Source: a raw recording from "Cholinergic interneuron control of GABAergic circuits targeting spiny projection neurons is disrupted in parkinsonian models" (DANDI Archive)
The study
Cholinergic interneurons release acetylcholine in the striatum, where it acts on GABAergic interneurons that regulate spiny projection neurons. The authors compare this circuit in healthy and Parkinson's-model mice.

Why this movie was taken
It is one of many repeated trials imaging electrically evoked acetylcholine release in control and model mice; it was not chosen for what it shows. This is a model animal (male C57BL/6, keyword dopamine depletion; mouse 2, slice 4, field 1, trial 3); the caption names no drug. A live 280 µm sagittal striatal slice is imaged by two-photon at 920 nm. GRAB-ACh3.0 is a membrane sensor that brightens on binding extracellular acetylcholine. Left: fluorescence, fixed linear contrast. Right: dF/F against the 3 s before the pulse, -20% (black) to +150% (white), heavily smoothed. The field is a 50 µm disc; corners and central dot are unscanned. The 195 frames are about 0.05 s apart (0 to 9.967 s). One pulse from a bipolar electrode outside the field is logged at 4.95 s. Three-frame smoothing blurs fast timing; flicker is photon noise; motion and bleaching are uncorrected. No structures are labelled.

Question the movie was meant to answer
Does the acetylcholine signal change around the time of a single electrical pulse in this slice, and if so how much, where and for how long?

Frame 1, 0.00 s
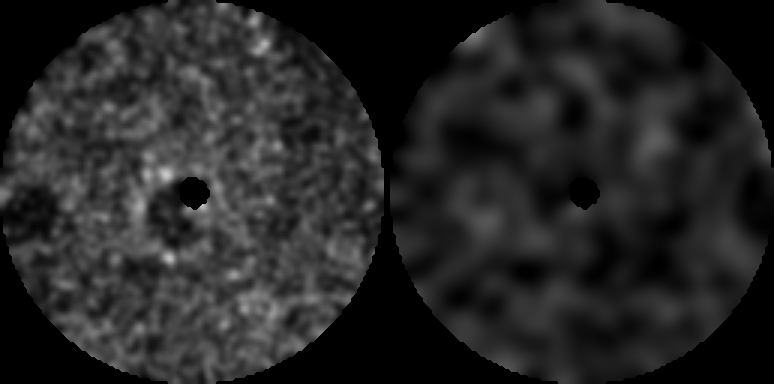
The tissue is striatal neuropil, a dense weave of dendrites, axons and glial processes in which cholinergic interneurons are rare but spread very large axonal arbors. In other slice work these neurons fire spontaneously, so acetylcholine is released even at rest, while acetylcholinesterase clears it quickly and muscarinic autoreceptors restrain further release. Dopamine normally also restrains them through D2 receptors; in this dopamine-depleted mouse that brake should be weakened, though one trial cannot show it.

GRAB-ACh3.0 sits in cell membranes and brightens as extracellular acetylcholine binds, so the fine, grainy fluorescence across the field reports sensor-bearing membrane plus whatever transmitter is bound. Two rounded dim areas, one beside the unscanned centre and one at the field's edge, are probably cell bodies, whose interiors lack surface sensor; the brighter points around the central one may be membrane or sensor clusters.

The pulse, almost 5 s away, should excite cholinergic axons directly, and perhaps other fibres that act on them. For now the slice is at rest: dF/F lies near zero, with faint patches that look like photon noise rather than local release. Steady resting acetylcholine could still be present, because dF/F shows only departures from baseline.

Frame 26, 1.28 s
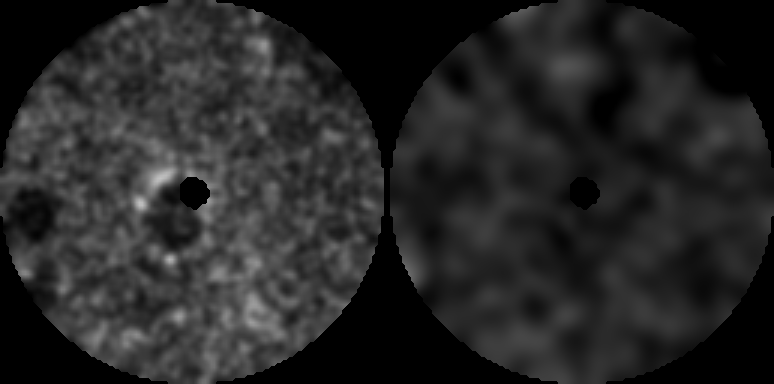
The slice stays at rest, with no field-wide acetylcholine transient through the first 1.3 s: dF/F remains near zero, and its faint patches change place from one moment to the next. In other work this sensor's signal decays over hundreds of milliseconds or longer, so real local release should linger at one site for several frames, which these patches do not. Cholinergic interneurons may still be firing spontaneously. Unsynchronised release, cleared quickly by acetylcholinesterase, could blend into a steady level that dF/F cancels, or produce events too small to rise above the photon noise.

The probable cell body beside the centre keeps its dim interior and a brighter partial rim in the same place. That persistence argues against bursts of transmitter, but a steady glow alone cannot tell surface sensor from sensor stored inside the cell or from autofluorescence. The dim interior is about 7-10 µm across, smaller than the 15-25 µm somata reported for cholinergic interneurons (PMC8878708), so this is more likely another cell type, unless only its edge is in the plane. The steady position also argues against large tissue drift, giving a usable baseline for the pulse.

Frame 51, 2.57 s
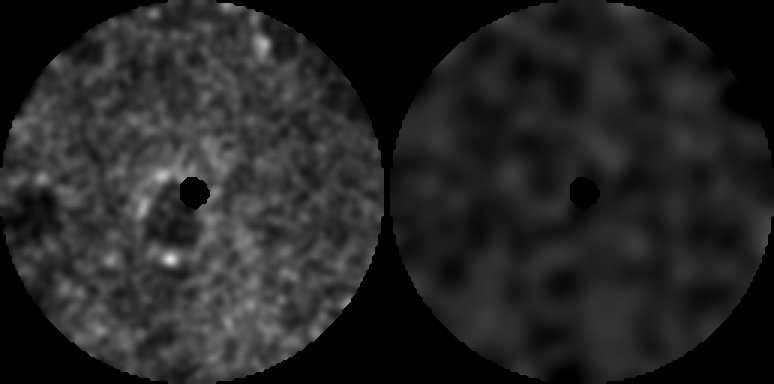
The slice remains at rest, with no acetylcholine transient visible through 2.57 s. Faint dF/F patches keep appearing in new places without growing or spreading, so they still look like photon noise rather than release from a cholinergic axon. The probable cell body's rim and the bright point beneath it flicker, but cause no lasting dF/F rise there, so they behave as fixed structures rather than sites of ongoing release. What makes them bright, whether dense sensor or autofluorescence, cannot be told at rest.

The 3 s reference period began at about 1.95 s, so dF/F now averages near zero partly by construction. The earlier frames lie outside that period yet sat only about 3% higher, a slow decline that bleaching could explain, which suggests that resting acetylcholine and sensor brightness did not shift greatly between them. Spontaneous cholinergic firing may continue, but synchronised release large enough to light up this neuropil has not occurred.

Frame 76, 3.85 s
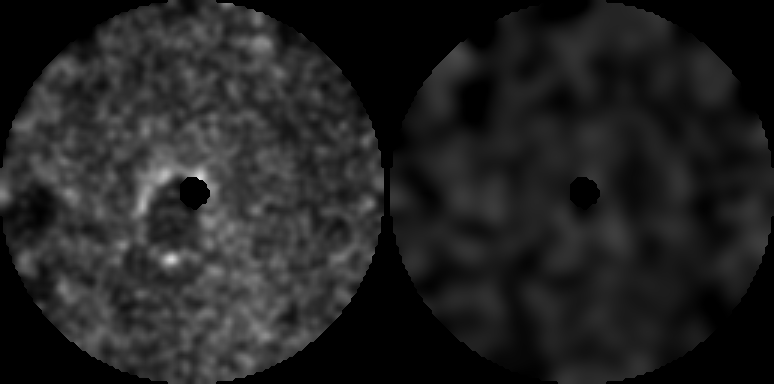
The slice is still at rest just over a second before the pulse, and no acetylcholine transient has appeared across the field or at any one site. dF/F stays near zero, and its faint patches come and go without building or spreading. The probable cell body keeps its dim interior, partial rim and neighbouring bright point, so the cell has stayed in place and in focus.

Nearly 4 s without a visible transient suggests that the cholinergic axons here are not releasing together in a large spontaneous burst. In other slice work, single interneurons fire a few times per second, so scattered release is probably continuing below detection. That tonic release could keep some terminals partly depressed, or restrained by muscarinic autoreceptors, when the pulse arrives. Whether dopamine loss has raised this tone cannot be read from dF/F, which removes any steady level.

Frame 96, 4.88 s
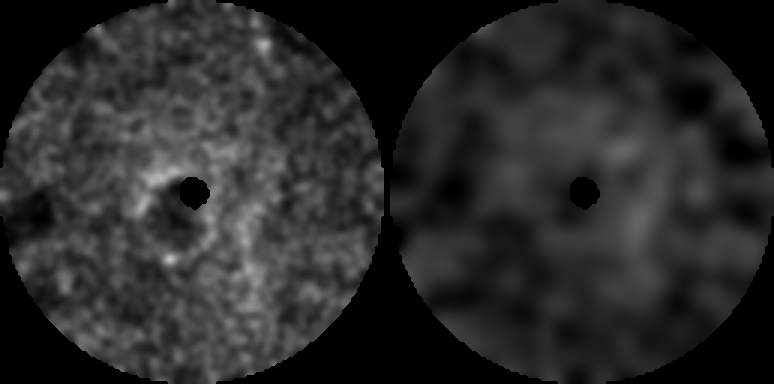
The slice stays at rest through 4.83 s. By 4.88 s extracellular acetylcholine seems to be starting to rise: GRAB-ACh3.0 brightens together across much of the central neuropil, by roughly 20% and more in patches beside the unscanned centre, while the outer neuropil is still near baseline. This is broader and more coherent than the earlier flicker, although only one frame shows it so far. The label falls just before the logged pulse, but the three-frame smoothing blends a quarter of the next frame into this one, so this is probably the leading edge of evoked release rather than a spontaneous burst.

The likely process is that the shock excites many cholinergic axons at once, calcium enters their varicosities, and the acetylcholine they release outpaces acetylcholinesterase locally. The interior of the probable cell body stays dim, as expected if the sensor sits on surface membrane. The uneven pattern may reflect clustered release sites, but noise or the order of scanning could also produce it, so it does not yet map where release began.

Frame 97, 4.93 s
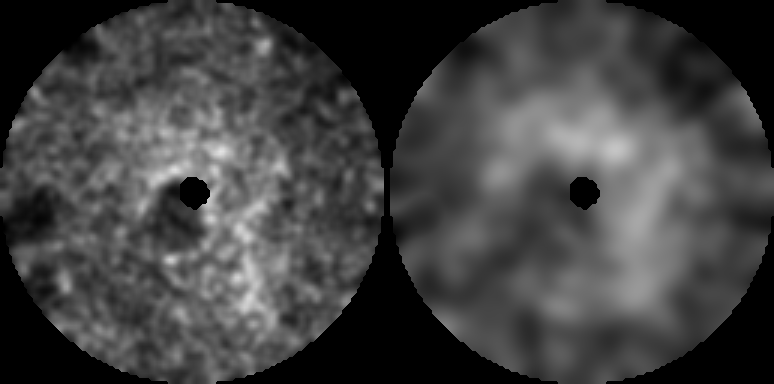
Acetylcholine release is now unmistakable. Within one frame GRAB-ACh3.0 climbs from roughly 20% to about 60-80% above baseline through much of the neuropil around the centre, with patches near or above 100%. The two patches that led at 4.88 s, beside the unscanned centre and in a band farther out on that side, have strengthened in place, which supports the earlier reading of a real onset rather than noise. The label still precedes the logged pulse slightly, but the pulse falls within this frame's 0.05 s sweep and smoothing adds signal from the next frame, so the true latency is hidden.

So steep and widespread a rise suggests that many varicosities were driven together, probably by direct axonal excitation, rather than transmitter spreading from one source. The outer neuropil has reached only about 20%. The same centre-before-edge order appears in other fields from control and model mice, so it probably means that the edge was scanned before the shock and the centre after it, not that release began centrally. The probable cell body's interior also lags, probably because it lacks surface sensor.

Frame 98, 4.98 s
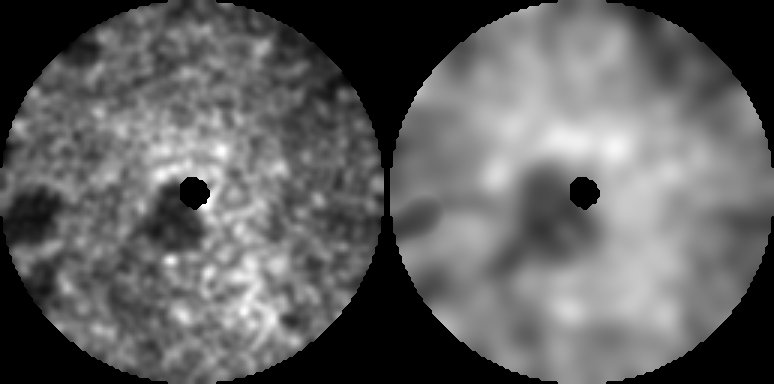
Acetylcholine now floods almost the whole field. GRAB-ACh3.0 reaches about 90-110% above baseline through most of the central neuropil and roughly 60% in much of the periphery. The early patches beside the centre have brightened in place to near the top of the display range. Neuropil on the far side of the probable cell body, which lagged at 4.93 s, has largely caught up, so its delay did not mean that release sites or sensor were absent there.

The signal fills in across the field rather than travelling as a tissue front, consistent with many varicosities firing together and their acetylcholine clouds overlapping; scan order and smoothing probably account for most of the centre's lead.

The probable cell body, and the dim one at the edge, now stand out as low-response silhouettes, though very dim pixels are also damped in dF/F. The central interior rises only about 20-40%, perhaps from out-of-focus membrane, supporting an interior that extracellular acetylcholine does not reach. The cell's bright rim is also a weak responder: it gains only about 40%, against roughly 100% in the neuropil just outside. Much of the rim's glow therefore probably comes from sensor held inside the cell or from autofluorescence, rather than from free surface sensor. Release is still outpacing acetylcholinesterase, or the sensor is still catching up; no decay is visible yet.

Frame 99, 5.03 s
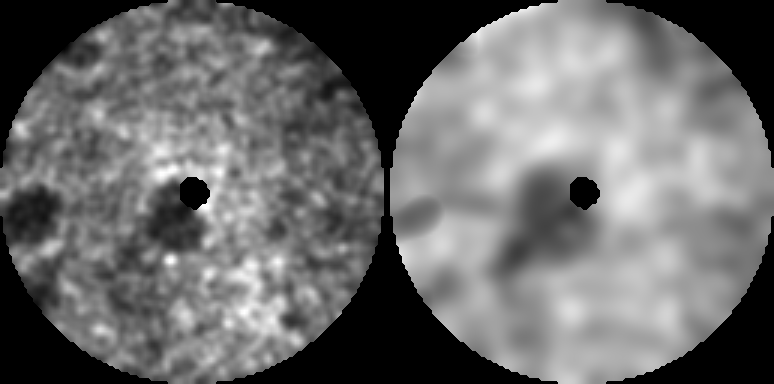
The acetylcholine signal is now at its highest over the field as a whole, and more even: GRAB-ACh3.0 averages about 90% above baseline in the neuropil. The centre levels off near 100% while much of the periphery climbs from roughly 60% to 80-100%, most clearly between the central cell body and the edge on its upper left. The brightest band beside the centre holds near 120-130%. At the centre, clearance by acetylcholinesterase and diffusion may now about match any remaining release, or sensor binding is nearing its maximum there. The outer catch-up need not be biological: the edge was probably sampled just before the shock in the preceding sweep, and smoothing stretches its rise over the next frames.

The interior of the probable cell body stays near 30%, despite the acetylcholine around it. A low-response strip running outward from it, near 35%, now stands out clearly against its brighter surroundings. Its resting fluorescence matches that of ordinary neuropil, so it is unlikely to be an empty dendrite interior; it may be a process of this cell whose sensor responds poorly, or neuropil that little acetylcholine reaches. No general decay is visible yet.

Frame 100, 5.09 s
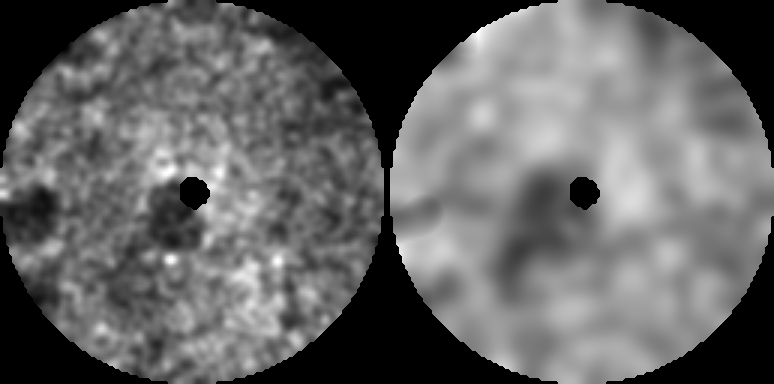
Acetylcholine has probably just passed its peak here. GRAB-ACh3.0 slips from roughly 100-120% to about 80-100% above baseline through much of the neuropil around the central cell body, and the band beside the centre dims only slightly, staying the strongest nearby. Because many separate areas dim together, this looks like more than flicker, though one frame cannot establish a decay. With no second pulse, evoked release has probably fallen off, letting acetylcholinesterase and dilution outpace it. The sensor unbinds with a lag, so free acetylcholine may have peaked earlier and fallen further than the fluorescence shows.

The periphery is mixed: neuropil beside the dim cell at the edge holds or brightens slightly while other parts fade, so no inward or outward wave of clearance is evident. The low-response strip still adjoins the central cell body and now reaches a little farther, which keeps a dendrite possible, but its changing outline could equally be poorly responding neuropil.

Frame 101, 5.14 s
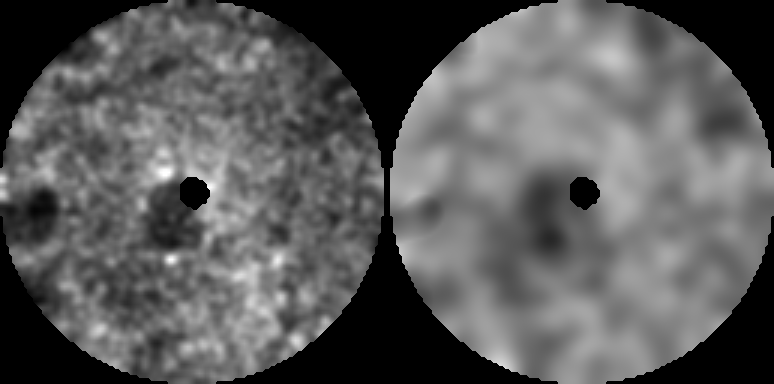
Acetylcholine's decline is now clear: the fall that was tentative at 5.09 s has continued across most of the neuropil. The strong band beside the centre drops from roughly 110-120% to 90-100% above baseline, and the neuropil above the central cell body from about 105-110% to 85-90%. The strongest areas lose most, so the response flattens without a clearing front, as expected if acetylcholinesterase acts throughout the tissue while diffusion evens out local peaks. Release has probably largely ended, and slow unbinding from GRAB-ACh3.0 may account for some of the remaining signal.

The central cell body's interior falls too, to about 15-30%, and close to baseline at its darkest, which fits its small rise being out-of-focus or blurred signal from surrounding membrane. The strip leading away from it stays near 30-35% and loses contrast mainly because the neuropil around it is falling. It has been the weakest-responding stretch of neuropil for several frames, which is hard to explain by noise, but its identity remains open. A small area near the opposite edge is now only about 25% above baseline, but weak fluorescence there makes early local clearance uncertain.

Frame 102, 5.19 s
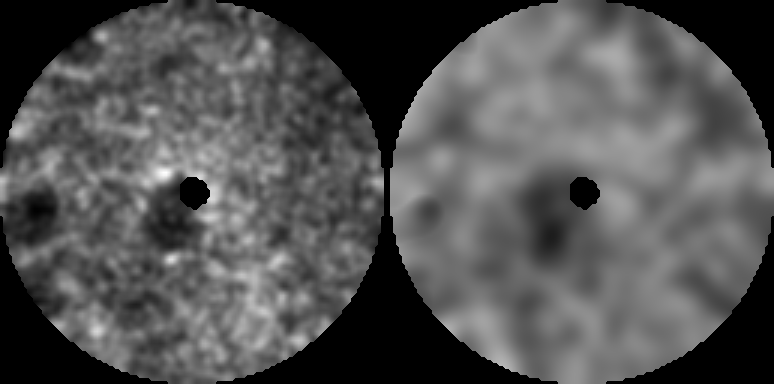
Acetylcholine keeps falling for a third frame: GRAB-ACh3.0 drops from roughly 60-80% to 50-70% above baseline through much of the neuropil. The strong patch beside the centre shrinks and slips to about 70-80%, while the neuropil between it and the nearest edge falls to around 50-65%. Decline at many separate sites, without a moving boundary, still favours acetylcholinesterase acting throughout the tissue, with diffusion also diluting the transmitter. Because the sensor releases acetylcholine slowly, free transmitter may be nearer rest than this signal suggests.

The decay is patchy. A short streak in the outer neuropil falls to about 30%, but it is new, and the small low area noted at 5.14 s has become broader and no deeper. Such changes are better explained by photon noise in dim tissue than by local hotspots of clearance. The central cell body's interior is near baseline in its darkest part, so its earlier rise was probably blur from surrounding membrane.

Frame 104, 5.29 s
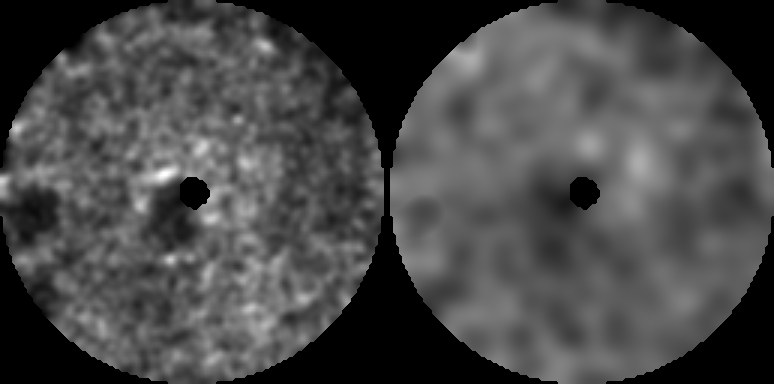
Acetylcholine keeps clearing: GRAB-ACh3.0 falls from roughly 50-70% to 40-55% above baseline in most of the neuropil, and somewhat lower beneath the central cell body. The signal has thus lost about half its peak by about 0.3 s after the pulse, with no second rise that would suggest a renewed burst of release. This pace combines acetylcholinesterase, diffusion and sensor unbinding, so it cannot measure enzyme activity or reveal an effect of dopamine loss.

Two small patches of neuropil near the centre stay near 75-85% over three frames while their surroundings fade by about a quarter. They could mark varicosities with stronger or longer release, or sensor that unbinds late. Smoothing makes neighbouring frames share data, so noise could exaggerate the plateau, but both patches were already among the stronger responders, which favours a real local difference.

The central cell body's silhouette is losing contrast mainly because the neuropil is falling towards it. Its interior had little response left to lose, and its darkest spot shifts, as noise would allow.

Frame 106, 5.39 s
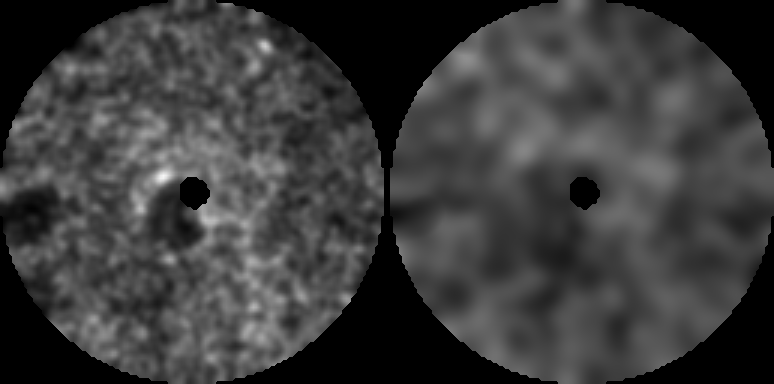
Acetylcholine is still clearing, and GRAB-ACh3.0 falls from roughly 40-55% to 25-40% above baseline through most of the neuropil, with no sign of renewed release. The loss is smaller than in the first steps of decay but similar as a fraction of what remained, as expected when acetylcholinesterase and diffusion remove transmitter in proportion to its concentration. Sensor unbinding must be at least this fast here, which limits how much lag it can add to the decay.

The two bright patches near the centre faded in place to about 50%, still some 20 points above their surroundings. Their brief persistence hints at somewhat stronger local release or slower clearance, but they are falling, so they are not sites of sustained release. Another patch above the central cell body has held near 55-60% for four frames while nearby neuropil fades; this too may be a real local difference, though noise in so small an area remains possible.

The central cell body's interior is close to baseline. The dim cell at the edge dips near or below it, probably noise in weak fluorescence rather than acetylcholine falling below its resting level.

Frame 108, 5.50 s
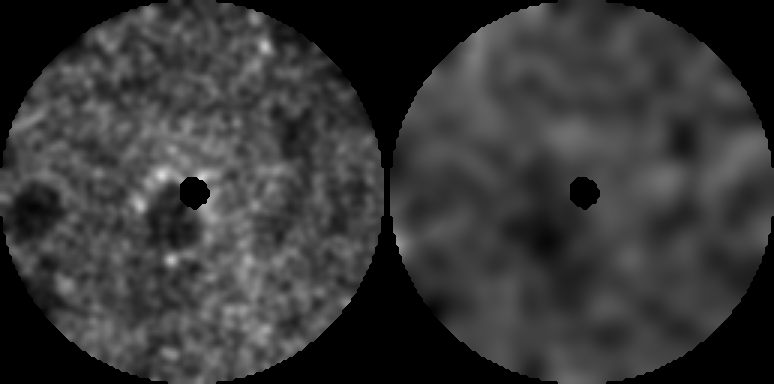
Acetylcholine is still clearing, but more slowly in absolute terms: GRAB-ACh3.0 eases from roughly 25-40% to 20-30% above baseline through most of the neuropil. About three-quarters of the peak response is gone some 0.55 s after the pulse. With little transmitter left, acetylcholinesterase and diffusion remove less per unit time, and the sensor's own unbinding may shape this tail. No rebound suggests that the interneurons have resumed firing together.

The patch above the central cell body has faded into its surroundings, so whatever held it up did not amount to sustained release. Another, on the opposite side of the centre, briefly reached about 50% and is already weaker. Neuropil just above the centre, among the strongest at the peak, still stands about 20 points above its surroundings. Beside the fading patch, a small spot of outer neuropil has sat near or below baseline for two frames, but shared smoothing and dim fluorescence make noise likelier than a clearance hotspot. The low-response area around the central cell body now spills past its outline, so it no longer maps the cell well.

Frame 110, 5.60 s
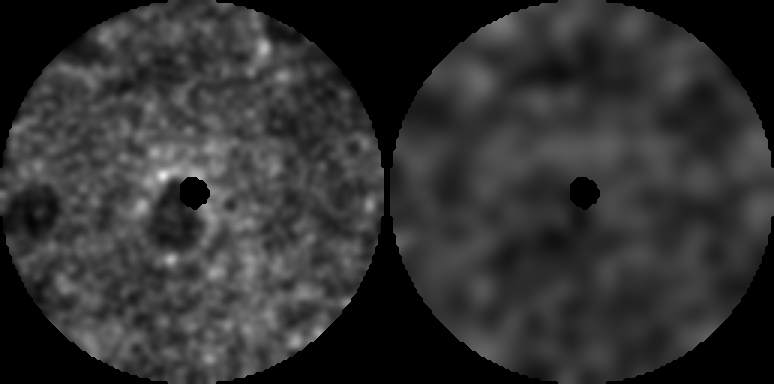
Acetylcholine is still draining towards rest, now slowly: GRAB-ACh3.0 slips from roughly 20-30% to 10-25% above baseline through most of the neuropil, with no renewed release. A small average elevation about 0.65 s after the pulse probably combines the last transmitter being hydrolysed or diluted with sensor that has yet to unbind, which this signal cannot separate.

Neuropil just above the centre holds near 45% at first, spreads sideways into a short band, then fades to about 35%. It was also among the strongest areas at the peak and has stayed 15-25 points above its surroundings since then, so it is probably neuropil that simply responded more, through denser release or better-responding sensor. Another patch near the upper-left edge stays near 40%; it is closer to the noise, and slightly slower clearance cannot be excluded at either site.

The near-baseline spot in outer neuropil largely filled in before a broader low area appeared nearby, further weakening the idea of a clearance hotspot. The central cell body keeps its dim interior in the fluorescence, so its fading dF/F silhouette reflects the waning response around it, not a change in the cell.

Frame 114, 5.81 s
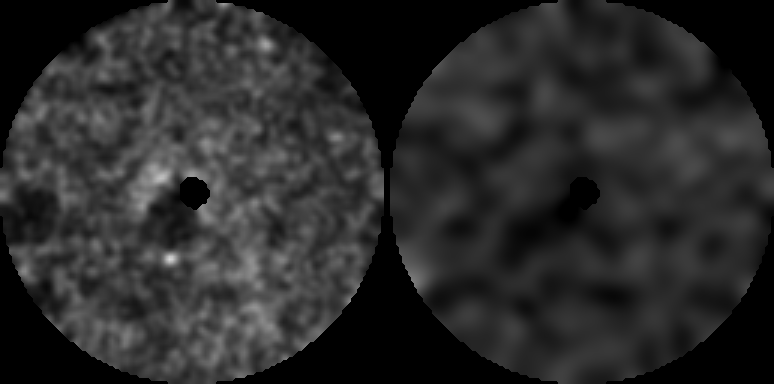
Acetylcholine is in the last, shallow part of its return to rest: GRAB-ACh3.0 eases from roughly 10-25% to about 5-15% above baseline across most of the neuropil by about 0.85 s after the pulse, with no second release. What remains is probably a little transmitter still being cleared plus sensor that has yet to unbind, although uncorrected drift in brightness now matters for so small an elevation.

The two patches that had seemed slower to clear did not last. The one near the upper-left edge faded by 5.70 s, with a near-baseline spot appearing close by, and the band above the centre had joined its surroundings by about the same time. The band's strength since the peak makes it more than noise, but its loss now argues against a lingering release site.

The central cell body's dF/F falls well below baseline at 5.81 s. Its interior is dim, so few photons or a slight focus shift can produce that; both probable cell bodies also look less sharply outlined. It is not evidence that acetylcholine undershot its resting level.

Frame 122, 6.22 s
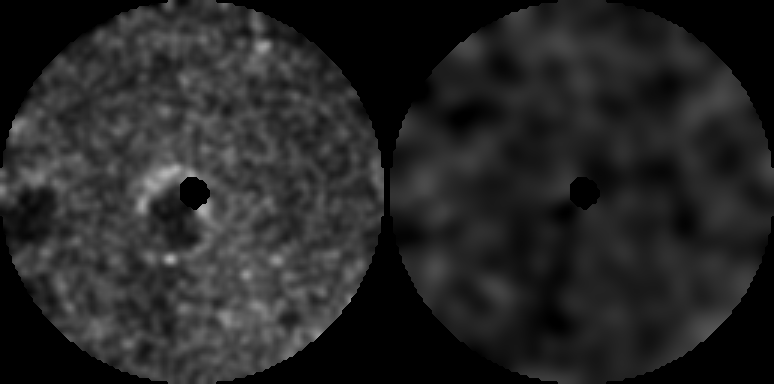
Acetylcholine is now close to its resting level: GRAB-ACh3.0 eases from about 5-15% to roughly 0-10% above baseline across most of the neuropil by about 1.3 s after the pulse. The last decline is barely larger than the flicker, so the exact end of clearance cannot be fixed, and uncorrected drift or bleaching could hide a small remainder. Acetylcholinesterase and diffusion have evidently removed nearly all the evoked transmitter, and no second synchronous release has followed. Scattered tonic firing may have resumed unseen.

A patch between the two probable cell bodies brightened around 6.01-6.06 s but was gone by 6.17 s. So brief a rise, shared through smoothing, is better read as noise than as spontaneous release.

The central cell body's rim is again a clear arc around a dim interior, so the softer outline at 5.81 s was temporary. The arc stands out now because the neuropil around it has dimmed: the rim itself gained only about 40% at the peak, so much of its steady glow is probably internal sensor or autofluorescence rather than surface sensor.

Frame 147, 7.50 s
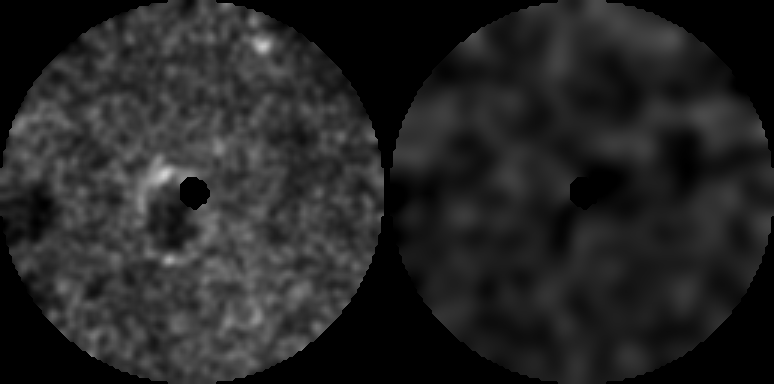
The neuropil has settled at rest: GRAB-ACh3.0 stays within a few percent of baseline on average from 6.4 to 7.5 s, with no second synchronous release. Brighter and darker dF/F patches keep changing place, much as they did before the pulse. The dark patch beside the unscanned centre at 7.50 s is only faintly hinted at 0.2 s earlier, so it looks like noise rather than local loss of acetylcholine.

No sustained field-wide dip below baseline follows the response either. In other work, cholinergic interneurons can pause after a synchronous burst, partly through dopamine acting on D2 receptors. A pause here would lower the signal visibly only if resting acetylcholine contributed enough to baseline, so the absence of a dip neither excludes a pause nor shows an effect of dopamine loss.

The central cell body keeps its rim and dim interior, and the return to baseline brightness suggests that the sensor-bearing tissue remained stable and largely in focus.

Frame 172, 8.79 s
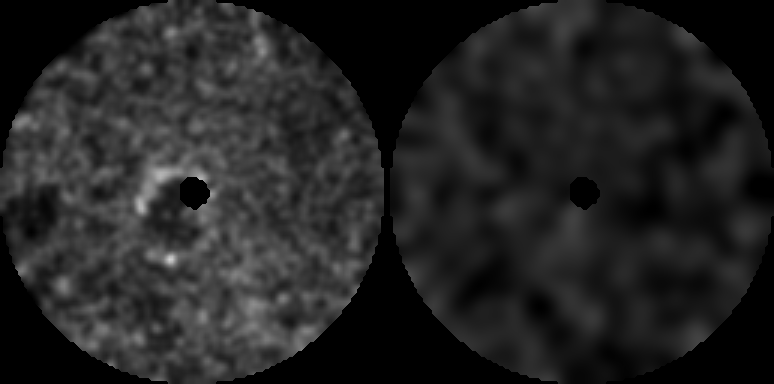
The slice remains at rest nearly 4 s after the pulse, with no second synchronous release of acetylcholine. GRAB-ACh3.0 stays near its pre-pulse level across the neuropil, and its faint patches keep changing place. The dark patch beside the unscanned centre at 7.50 s was gone by 7.71 s, and a brighter one at the field's edge at 8.58 s had faded by 8.79 s, so both fit noise better than local changes in transmitter.

The single shock therefore produced one self-limited transient, with no visible rebound burst when interneurons might have resumed firing. Resting brightness alone does not show that the terminals have recovered: vesicle depletion or muscarinic autoinhibition could still reduce release, and only a second pulse would test that. Tonic firing also remains hidden.

The central cell body keeps its rim, dim interior and neighbouring bright point in the same places, so the stimulus left no visible lasting disruption, whatever makes the rim bright.

